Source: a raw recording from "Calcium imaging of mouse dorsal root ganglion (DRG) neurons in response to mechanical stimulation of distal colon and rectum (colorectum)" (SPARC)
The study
The authors remove mouse colorectum with its spinal nerves and attached DRGs, stimulate the colorectum mechanically and then chemically, and image whole ganglia to find which sensory neurons respond and where they lie.

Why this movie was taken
It is one of many recordings made to survey colorectal afferents across ganglia and stimuli; it was not chosen for what it shows. It films a live T13 DRG from a male mouse (14.8 weeks, saline group) in widefield. VGLUT2 neurons express GCaMP6f, brighter when calcium rises. Only a small share of a ganglion's neurons serve the colon. The stimulus, inferred from the file name, is probably graded colorectal distension (15 to 60 mmHg); onset times are not recorded. Top: fluorescence as deposited, reduced in size. Bottom: same field, aligned, showing each spot's rise over baseline relative to its surroundings (black none, white 4%), lightly smoothed. It hides field-wide changes; focus shifts, movement or debris can also light it up, and rings or crescents are probably dust. 175 frames, 0 to about 35 s (timed from this mouse's other recordings), one kept in 12, so brief events can be missed. Scale not recorded.

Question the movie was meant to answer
Do any neurons in this ganglion change their calcium signal during the recording and, if so, which, where and when?

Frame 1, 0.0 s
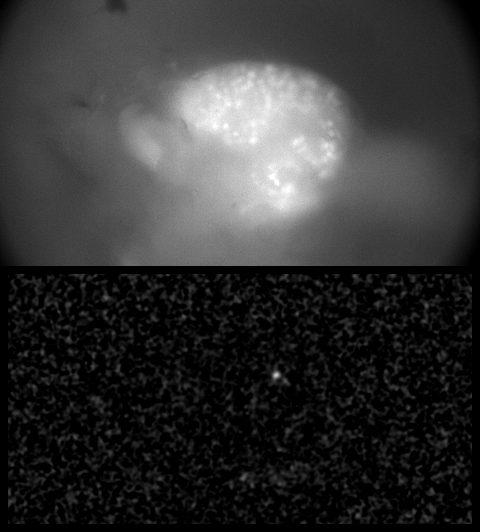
This is a T13 dorsal root ganglion, where sensory neuron cell bodies cluster around bundles of axons. Each neuron sends one branch to the periphery and another toward the spinal cord. VGLUT2 neurons carry GCaMP6f, and their somata stand out as bright dots packed along the ganglion's rim and in a second group at its opposite side. The smoother, dimmer zone between them is probably axon-rich. Differences in resting brightness may reflect expression, depth or resting calcium, so a bright soma is not necessarily an active one.

In colonic afferents, stretch is known to open mechanosensitive channels at the endings. Spikes then travel to the ganglion and, where they invade the soma, open voltage-gated calcium channels. The experiment probably uses distension to find the few neurons here that serve the colon.

Most of the ganglion shows no local rise above baseline now. One soma-sized spot is already elevated, where the large cell group borders the dimmer core. It is probably a neuron with calcium raised by ongoing or recent firing, since its rise is compact and its neighbours stay quiet. A single frame cannot exclude a focus effect, or tell spontaneous firing from an early response, because stimulus onset is unknown.

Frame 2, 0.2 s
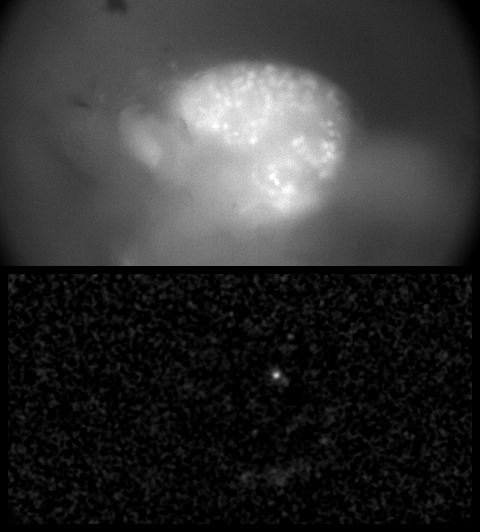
The same single neuron, where the large cell group meets the dimmer core, still holds raised calcium. Its spot stays compact, in the same place and about as strong as before, which argues against a one-frame noise flicker, though not against a steady focus offset. Persistence over 0.2 s is expected even if firing has stopped: in other neurons, GCaMP6f signals take several tenths of a second or longer to fall after a burst, and large somata clear calcium slowly. So the neuron may still be firing or may be recovering from an earlier burst.

A second soma, packed near the outer rim of the large group, shows a faint compact rise of roughly 1%. It could be a neuron firing a spike or two, but it stands only a little above the background flicker, so I hold it as possible.

A few fainter points and a diffuse haze along the far edge of the second cell group barely exceed the flicker. The haze lacks a soma's compact outline and probably reflects slight tissue or focus shift, so I would not count it as a response yet.

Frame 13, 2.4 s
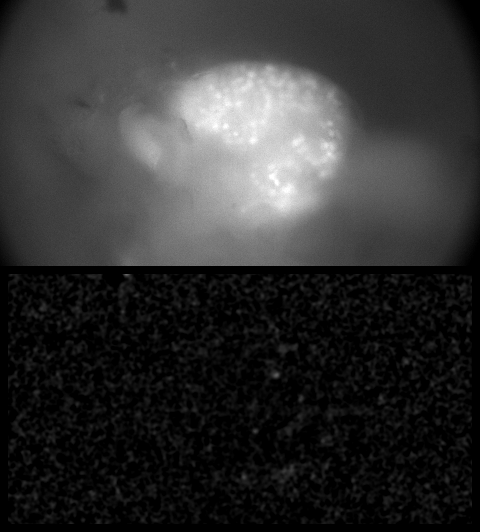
The first neuron is returning toward resting calcium, but not smoothly. Its rise fades only slightly until about 1.0 s, drops by roughly a third by 1.2 s, pauses, and at 2.4 s still keeps a little under half of its starting height. The near-level first second suggests spikes were still arriving, or calcium was still leaving a heavy load slowly, before entry fell behind removal. In sensory neurons generally, membrane pumps, the endoplasmic reticulum and mitochondria clear somatic calcium, and GCaMP6f's own unbinding adds a short lag. Tissue movement cannot explain the fall, because the ganglion stays still throughout.

A faint tail beside the soma fades with it. It could be the neuron's initial axon, a neighbouring cell or scattered light. The possible rise in the outer-rim soma is gone by 0.8 s.

A further soma-sized spot, on the core side of the smaller cluster, brightens by about 2% between 0.8 and 1.4 s and then holds. It looks weaker in the rise-over-baseline view, whose baseline absorbs long changes. A fast, compact, lasting step in still tissue probably marks a neuron beginning to fire steadily. The haze along the second group's far edge persists without resolving into somata.

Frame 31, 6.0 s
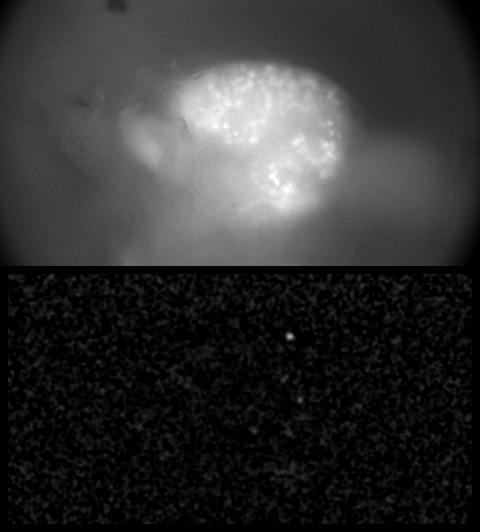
A neuron in the packed somata near the outer rim of the large cell group is now firing in brief episodes. Its calcium begins to rise at about 2.6 s, peaks near 3.4 to 3.6 s, is still about half raised at 4.2 s and is mostly cleared by about 4.6 s. It rises again from 5.8 s and is strong at 6.0 s. Two compact rises in the same soma, with quiet neighbours, argue against drifting debris or tissue movement. The first is probably a short burst or a few spikes: calcium enters, then falls by half in about 0.5 s, near GCaMP6f's own decay speed. The first neuron's slow decline suggests a larger calcium load or slower clearance; it approaches baseline only by about 4.8 s and does not fire again.

The repeat could be spontaneous firing or the start of a distension response; without onset times I cannot tell. The neuron beside the smaller cluster keeps the calcium it gained near 1.2 s and creeps slightly higher, as slow, steady firing would produce, although a small drift that begins near 4 s could add to the later creep. The haze weakens, so I do not count it.

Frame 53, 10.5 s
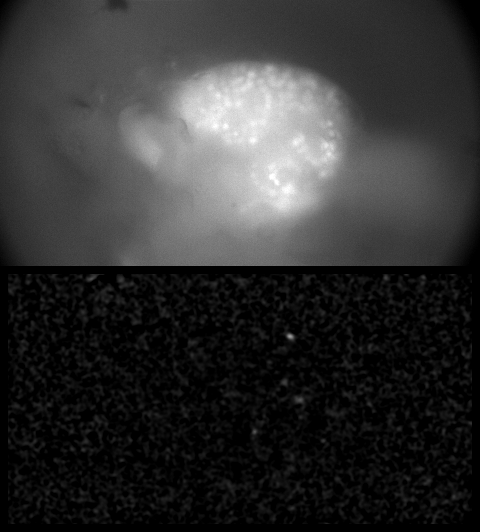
The rim neuron is now in a much longer episode than its first one. Its calcium climbs from 5.8 s to a peak of about 7.5% above its quiet level by 6.8 s, sags, recovers slightly at 8.2 to 8.4 s, and falls steeply from about 9 s to under a quarter of its peak at 10.3 s. At 10.5 s it has turned upward again.

This soma halved its earlier, smaller rise in about 0.5 s, so clearance alone does not explain calcium still near its peak two seconds later. The neuron probably kept firing until about 9 s, and firing may have slowed as stretch-sensitive afferents do under sustained distension; splanchnic colonic stretch afferents, the pathway expected at T13, adapt faster than pelvic ones (PMC6288476). The upturn at 10.5 s suggests new spikes, though the tissue is beginning a slight shift. Spontaneous bursting remains possible.

The neighbouring somata stay quiet, and the first neuron does not fire again. The neuron beside the smaller cluster stays raised, dipping slightly from about 9 to 10.3 s while the tissue is briefly displaced, so the dip is probably movement and the sustained level is not.

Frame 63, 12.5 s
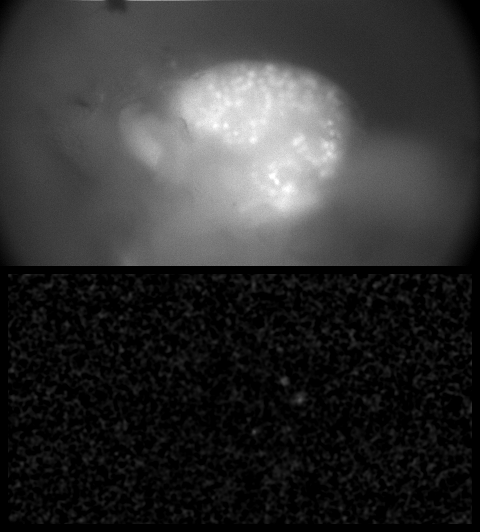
The rim neuron probably fires a short extra burst before its long episode ends. Its calcium, already falling steeply, more than doubles between 10.3 and 10.7 s, then falls by half in about 0.8 s and is only faintly above its quiet level at 12.5 s. A slight tissue shift happens at the same moment, but that shift persists while the soma's rise decays, so movement alone does not explain it. The tail is therefore not one smooth clearance: renewed calcium entry interrupts it, and only afterwards do pumps and organelles finish removing the load. If this was a distension response, the afferent either adapted or lost its stimulus; calcium alone cannot separate these.

A soma-sized spot between the rim neuron and the smaller cluster strengthens by about 1% to 11.5 to 11.9 s, then weakens. It lies beside the first neuron, where the faint tail was seen at the start, so a neighbouring neuron is a good explanation for both. It probably fires weakly, but the change is small.

The neuron beside the smaller cluster holds its raised calcium throughout, consistent with steady firing that does not follow the rim neuron's bursts.

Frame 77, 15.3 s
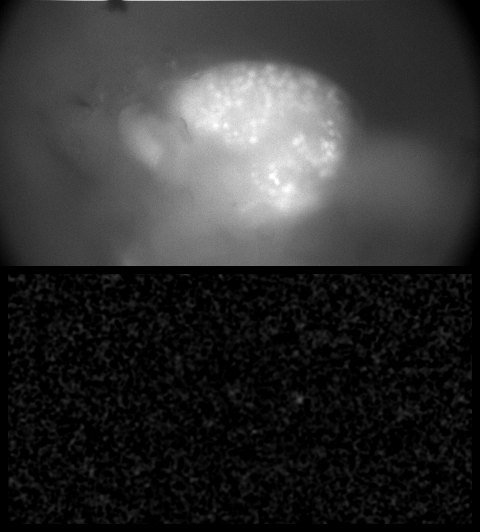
The ganglion is in a quieter stretch, with no neuron showing a strong new calcium rise. The rim neuron has been at its quiet level since about 13 s, so its long episode has not been followed by another detectable burst. If distension is still applied, the neuron has probably adapted; if it has been released, the drive has gone. This silence cannot separate the two, and a spontaneous burster could also pause this long. The first neuron is still silent too.

The weak spot between the rim neuron and the smaller cluster brightens a second time, at 14.1 to 14.5 s, about as much as near 11.7 s, and is nearly lost by 15.3 s. The tissue is not shifting then, so two small transients in one soma-sized place probably mark a neuron firing a few spikes, with moderate confidence.

The neuron beside the smaller cluster stays raised, almost unchanged. Since it stepped up within about 0.6 s in still tissue near the start, a lasting focus offset is now a poorer explanation than slow, steady firing.

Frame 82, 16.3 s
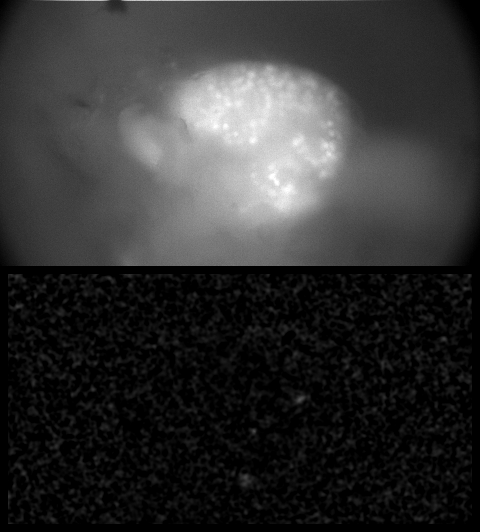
The ganglion still shows no clear new burst, but a diffuse patch at the second group's far edge, where part of the early haze lay, is gaining signal. It builds in steps from about 14.5 s to 16.3 s. If it were a neuron starting to fire a burst, a compact soma should sharpen and then decay over the next seconds. So far the patch is loose, and no distinct soma lies beneath it.

The edge of a dark object outside the ganglion lights up from 15.5 to 16.1 s, and the tissue does slip slightly back toward its starting position just then. The patch began rising about a second earlier, so this slip can account for only part of it. A moving colorectum could tug on the nerves, but that is a guess.

The neuron beside the smaller cluster stays raised without strengthening, and a faint point on the near side of the second group barely exceeds the flicker. The rim neuron and the first neuron remain at baseline, so any stimulus change here has not visibly re-excited either one.

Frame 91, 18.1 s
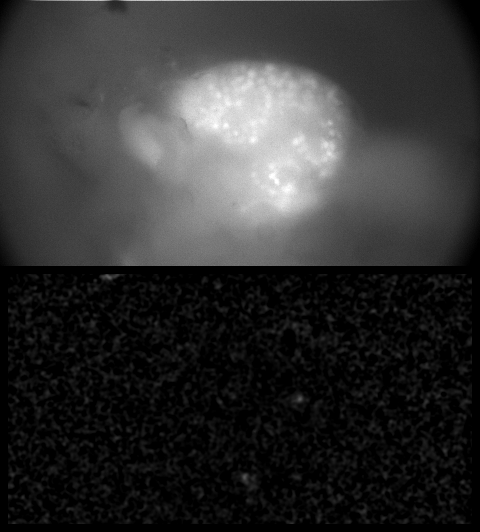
The ganglion stays without a new burst, and the far-edge patch has not behaved like a neuron that fired one. A burst should have given a compact soma that then faded, but the patch stays loose and about equally weak from 16.3 to 18.1 s. The tissue slips once more at about 17.1 to 17.3 s, when the edge of the dark object outside the ganglion lights up most strongly, and the patch does not change with it. A sideways shift is therefore a weak explanation. A slow drift in depth, or steady low-rate firing in a deep, blurred neuron, could both look like this.

The faint point on the second group's near side comes and goes within the flicker, so I do not count it as firing. The neuron beside the smaller cluster holds its raised calcium through the same slip, which again favours sustained firing over movement.

The rim neuron has now been silent for about 5 s, and its fluorescence stays flat at its quiet level through the slip, so whatever drove its long episode has not visibly returned.

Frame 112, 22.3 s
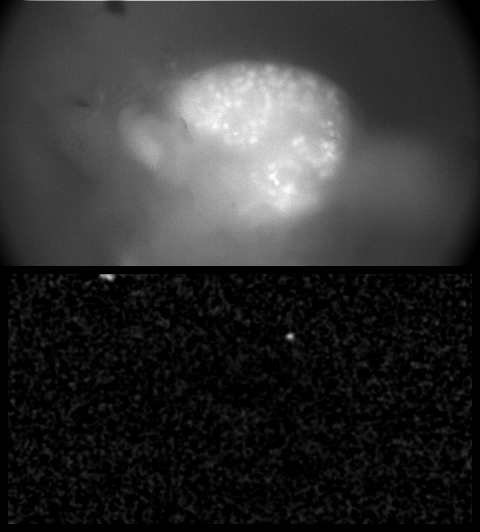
The rim neuron appears to be firing again after nearly 9 s of silence. A compact, soma-sized rise stands at its place among the outer somata: it begins faintly at about 21.7 to 21.9 s, is clear by 22.1 s and is strong at 22.3 s. Such an onset, within about 0.6 s, fits spikes opening somatic calcium channels. The neighbouring somata stay quiet. The neuron can therefore still be excited: its silence was not exhaustion, though adaptation followed by recovery, a new stimulus step or spontaneous bursting would all fit.

The tissue shifts slightly at about 22 s, and the edge of the dark object outside the ganglion is strongest at 22.3 s. A distension step could cause both, but that is a guess. Movement alone is unlikely, because similar slips near 15.6, 17.2 and 20.2 s produced no rise in this soma.

The neuron beside the smaller cluster loses about half its rise between 18.7 and 20.3 s, then holds level. It was probably slowing rather than stopping, although the slip at 20.2 s may exaggerate the fall. The far-edge patch fades gradually over the same period, so its cause stays open.

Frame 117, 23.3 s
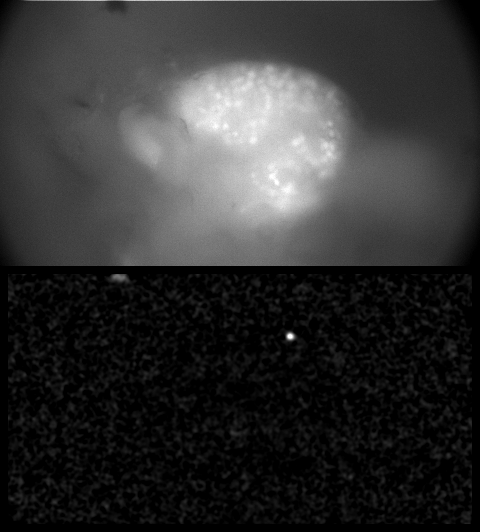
The rim neuron is firing a sustained train, confirming the restart suspected at 22.3 s. Its calcium holds roughly level to 22.7 s, then climbs again from 22.9 s and is close to the display's 4% ceiling by 23.3 s. After its first brief burst this soma lost half its signal in about 0.5 s, so a signal still growing a second after onset needs continued calcium entry. New spikes are probably arriving faster than pumps and organelles can clear the load, and the second climb suggests firing quickened or a further burst arrived.

Movement is now a weaker explanation: the edge of the dark object outside the ganglion fades by 22.9 s and returns by 23.3 s, while the soma's rise only grows. That movement could still accompany a stimulus.

The build-up resembles the start of the long episode at 6 s but is slower, so the same drive may have returned more gradually. No new neuron joins; the one beside the smaller cluster stays partly raised without following this onset.

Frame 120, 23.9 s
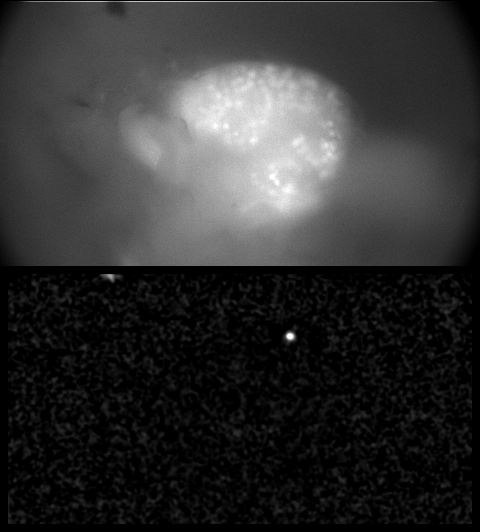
The rim neuron keeps its calcium high, so its renewed episode has lasted about 2 s. From 23.3 to 23.9 s its soma stays near or at the display's 4% ceiling, and the bright spot looks slightly broader by the end. The soma's fluorescence, which is not clipped in the recording itself, is still climbing to about 7% above its quiet level, so the widening means more blurred light passes the visible threshold rather than the cell changing size or a neighbour joining. After its first brief burst, calcium fell by half in about 0.5 s; here there is no decline over the same time. Entry is therefore probably exceeding clearance or keeping pace with it, which points to continued firing.

The edge of the dark object outside the ganglion keeps changing shape and strength, so the preparation is still moving slightly, yet the soma's signal does not follow those fluctuations. No other neuron shows a clear rise. The drive could be distension or spontaneous bursting.

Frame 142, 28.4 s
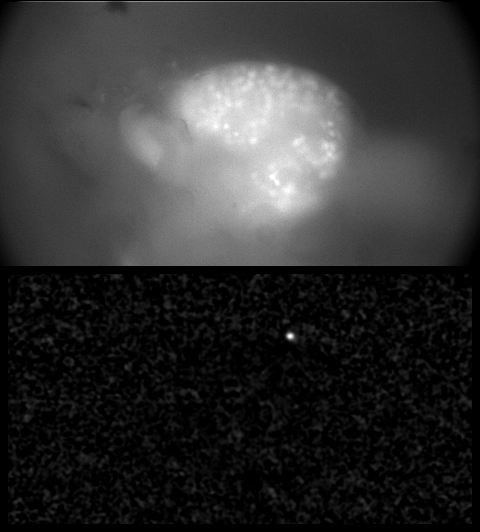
The rim neuron holds its calcium high for much longer than in its earlier long episode, and only now is it beginning to recover. Its fluorescence stays level at about 7 to 7.5% above its quiet level from 23.9 to 27 s, then falls by roughly a quarter by 28.4 s, with the soma still bright and compact. In the episode that began near 6 s, calcium reached about the same height but was already falling within 2 to 3 s. Equal peaks with unequal durations suggest a longer train here, not simply a larger load, and firing may now be slowing. The plateau itself needs continued entry; slow release from mitochondria could prolong the fall that follows. GCaMP6f nearing its own limit is unlikely at so small a rise, although out-of-focus light lowers the apparent percentage.

The edge of the dark object outside the ganglion fades from about 26 s and is nearly gone by 28.4 s, while the soma stays bright, so movement is an unlikely source of its signal. A sustained or stronger distension step would fit, as would a longer spontaneous burst. No new neuron joins, and the one beside the smaller cluster sinks most of the way to its starting level.

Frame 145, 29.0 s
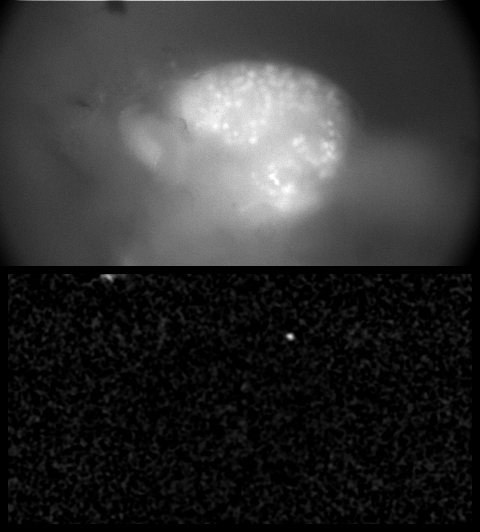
The rim neuron is still recovering slowly. Its calcium stays clearly raised, but the bright spot shrinks and dims by about a fifth between 28.4 and 29.0 s, some 7 s after this episode began. After its first brief burst, the same soma lost half its signal in about 0.5 s; over a similar time now it loses far less. So either spikes are still arriving at a lower rate, or the heavy calcium load is leaving slowly as mitochondria return what they took up. The decline is too slight so far to separate these.

The edge of the dark object outside the ganglion lights up again from 28.8 s and strengthens to 29.0 s while the soma dims, as the tissue slips slightly. The two signals move in opposite directions, further evidence that the soma's rise is not simply movement, though the slip could exaggerate the last dimming. Release of distension could shift the tissue and remove the drive together, but that is a guess. No other neuron joins.

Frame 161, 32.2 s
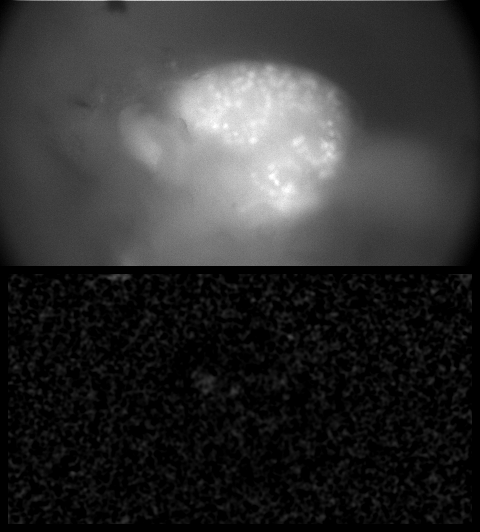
The rim neuron has nearly returned to resting calcium, ending an episode of about 10 s, the longest in this recording. The slow dimming first reverses: its soma brightens again by about a fifth from 29.0 to 29.6 s. That favours a few more spikes, since slow mitochondrial release alone should keep declining. Calcium then falls from about 30 s, halving in roughly 1.3 s, and is barely above the flicker at 32.2 s. The fall probably marks firing becoming sparse or stopping, with pumps and organelles clearing the rest. It is still slower than after the first small burst, as expected if a large load takes longer to clear. Release of distension, adaptation or the end of a spontaneous burst would all fit.

The weak soma-sized spot beside the first neuron also flickers up briefly, at 29.2 to 29.6 s, and fades within about a second. It may be the same weakly firing neighbour, excited at about the same time as the rim neuron, but a slip just before makes this uncertain.

A loose patch appears within the large group near the dark crease from about 31.2 s and persists to 32.2 s. It is broader than a soma and could be a blurred neuron or a depth drift, so I do not count it.

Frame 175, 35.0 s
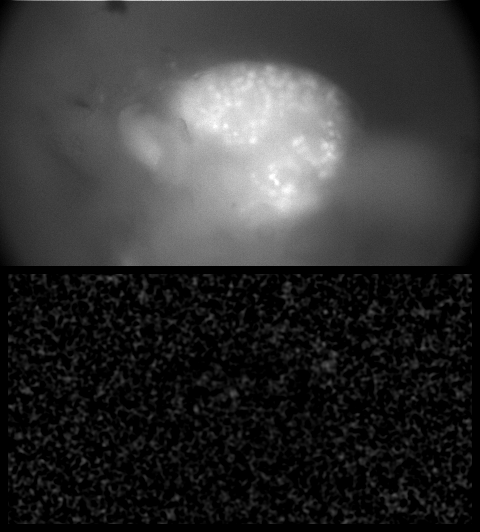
The rim neuron is not finished: it probably fires one more brief burst after its long episode. Its calcium, barely above the flicker at 32.2 s, rises again by 32.6 to 32.8 s, peaks near 33.0 to 33.2 s as a compact soma-sized rise, then halves in about 0.6 s and is back near its quiet level by 35.0 s. Its height and clearance resemble the first small burst near 3.5 s, and suggest only a few spikes. So the fall after 30 s reflected a pause in firing, not lost excitability. Irregular bursting, or residual or changing colorectal drive, would both fit.

The loose patch beside the dark crease weakens without sharpening. A new diffuse patch builds from about 33.0 s where the large group's rim curves toward the second group, and is still at its highest when the recording ends. A fainter, more compact point on the large group's inner margin grows from the previous seconds to about 34.2 s and then holds. The tissue shows no sideways slip in this period, so these could be neurons beginning to fire; slow depth drift is equally possible, and the film stops before either decays. The rim neuron remains the only clear repeated responder.

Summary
Each sensory neuron's soma reports spikes that invade it: calcium enters through voltage-gated channels, GCaMP6f brightens, and pumps and organelles then clear the load. In this T13 ganglion most VGLUT2 neurons showed no clear local change. One neuron, where the large cell group borders the dimmer core, started with raised calcium, held it for about 1 s and recovered by about 4.8 s, so it had probably been firing at or before the start.

A second neuron, among the packed somata near the outer rim, was active repeatedly. It may have risen faintly at 0.2 s, rose briefly from 2.6 to about 4.6 s, then stayed raised from 5.8 to about 13 s, with an extra burst near 10.6 s. After nearly 9 s of silence it rose again from about 21.8 s, held level until 27 s, brightened once more at 29.6 s and had nearly recovered at 32.2 s. A last small rise peaked near 33.1 s. A third, beside the smaller cluster, stepped up by about 2% between 0.8 and 1.4 s, stayed raised to about 19 s and sank back by about 30 s. Calcium probably stayed high because continued spiking kept entry in step with clearance. Whether distension drove any of this is unknown.

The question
Yes: at least two neurons change their calcium signal, and probably three. The rim neuron is the strong case, with compact rises in one place and quiet neighbours, at 3.5 s, 5.8 to 13 s, 21.8 to 32 s and 33.1 s. The first neuron, raised from 0 to about 4.8 s, is likely, though only its decline was filmed. The neuron beside the smaller cluster is probable: its onset came while the tissue was still, but its slow fall could include focus drift. A spot next to the first neuron may have fired weakly near 11.7, 14.3 and 29.4 s. Diffuse patches remain uncertain. The movie answers which, where and when clearly for the rim neuron, and only partly for the ganglion: brief, deep or field-wide responses could be missed. It cannot show that any of these neurons serves the colorectum. In another recording of this ganglion in the same plane, labelled mucosal shear, the rim soma also brightens from about 23 s, so its activity is not confined to one recording.

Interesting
1. The rim neuron's two long episodes, about 7 and 10 s, reach the same peak height, but the later one holds a plateau. In a related preparation each pressure step lasted 5 s (PMC6513768), which neither episode matches simply. Graded distension, sensitisation or chance bursting could explain it. Confidence is high in the durations, low in the cause. Synchronised pressure records, repeated and shuffled steps, and unstimulated controls would test it.

2. The rim neuron's calcium halves in about 0.5 to 0.6 s after its two small rises, but in about 0.8 to 1.3 s during the final falls of its long episodes. Residual spikes or organelle uptake and release could slow it; mitochondria contribute to recovery after large calcium loads in sensory neurons (PMC6709205). I am fairly sure of the difference, unsure of the mechanism. Electrical trains of known spike number, with and without blocked mitochondrial uptake, would separate them.

3. The neuron beside the smaller cluster stays raised for some 18 s while the rim neuron bursts and falls silent, so the two probably do not share one simple drive. Tonic firing is one reading; slow focus drift after a real onset is another. Confidence is moderate in the onset, low in the rest. Imaging several focal planes with simultaneous spike recording would test it.

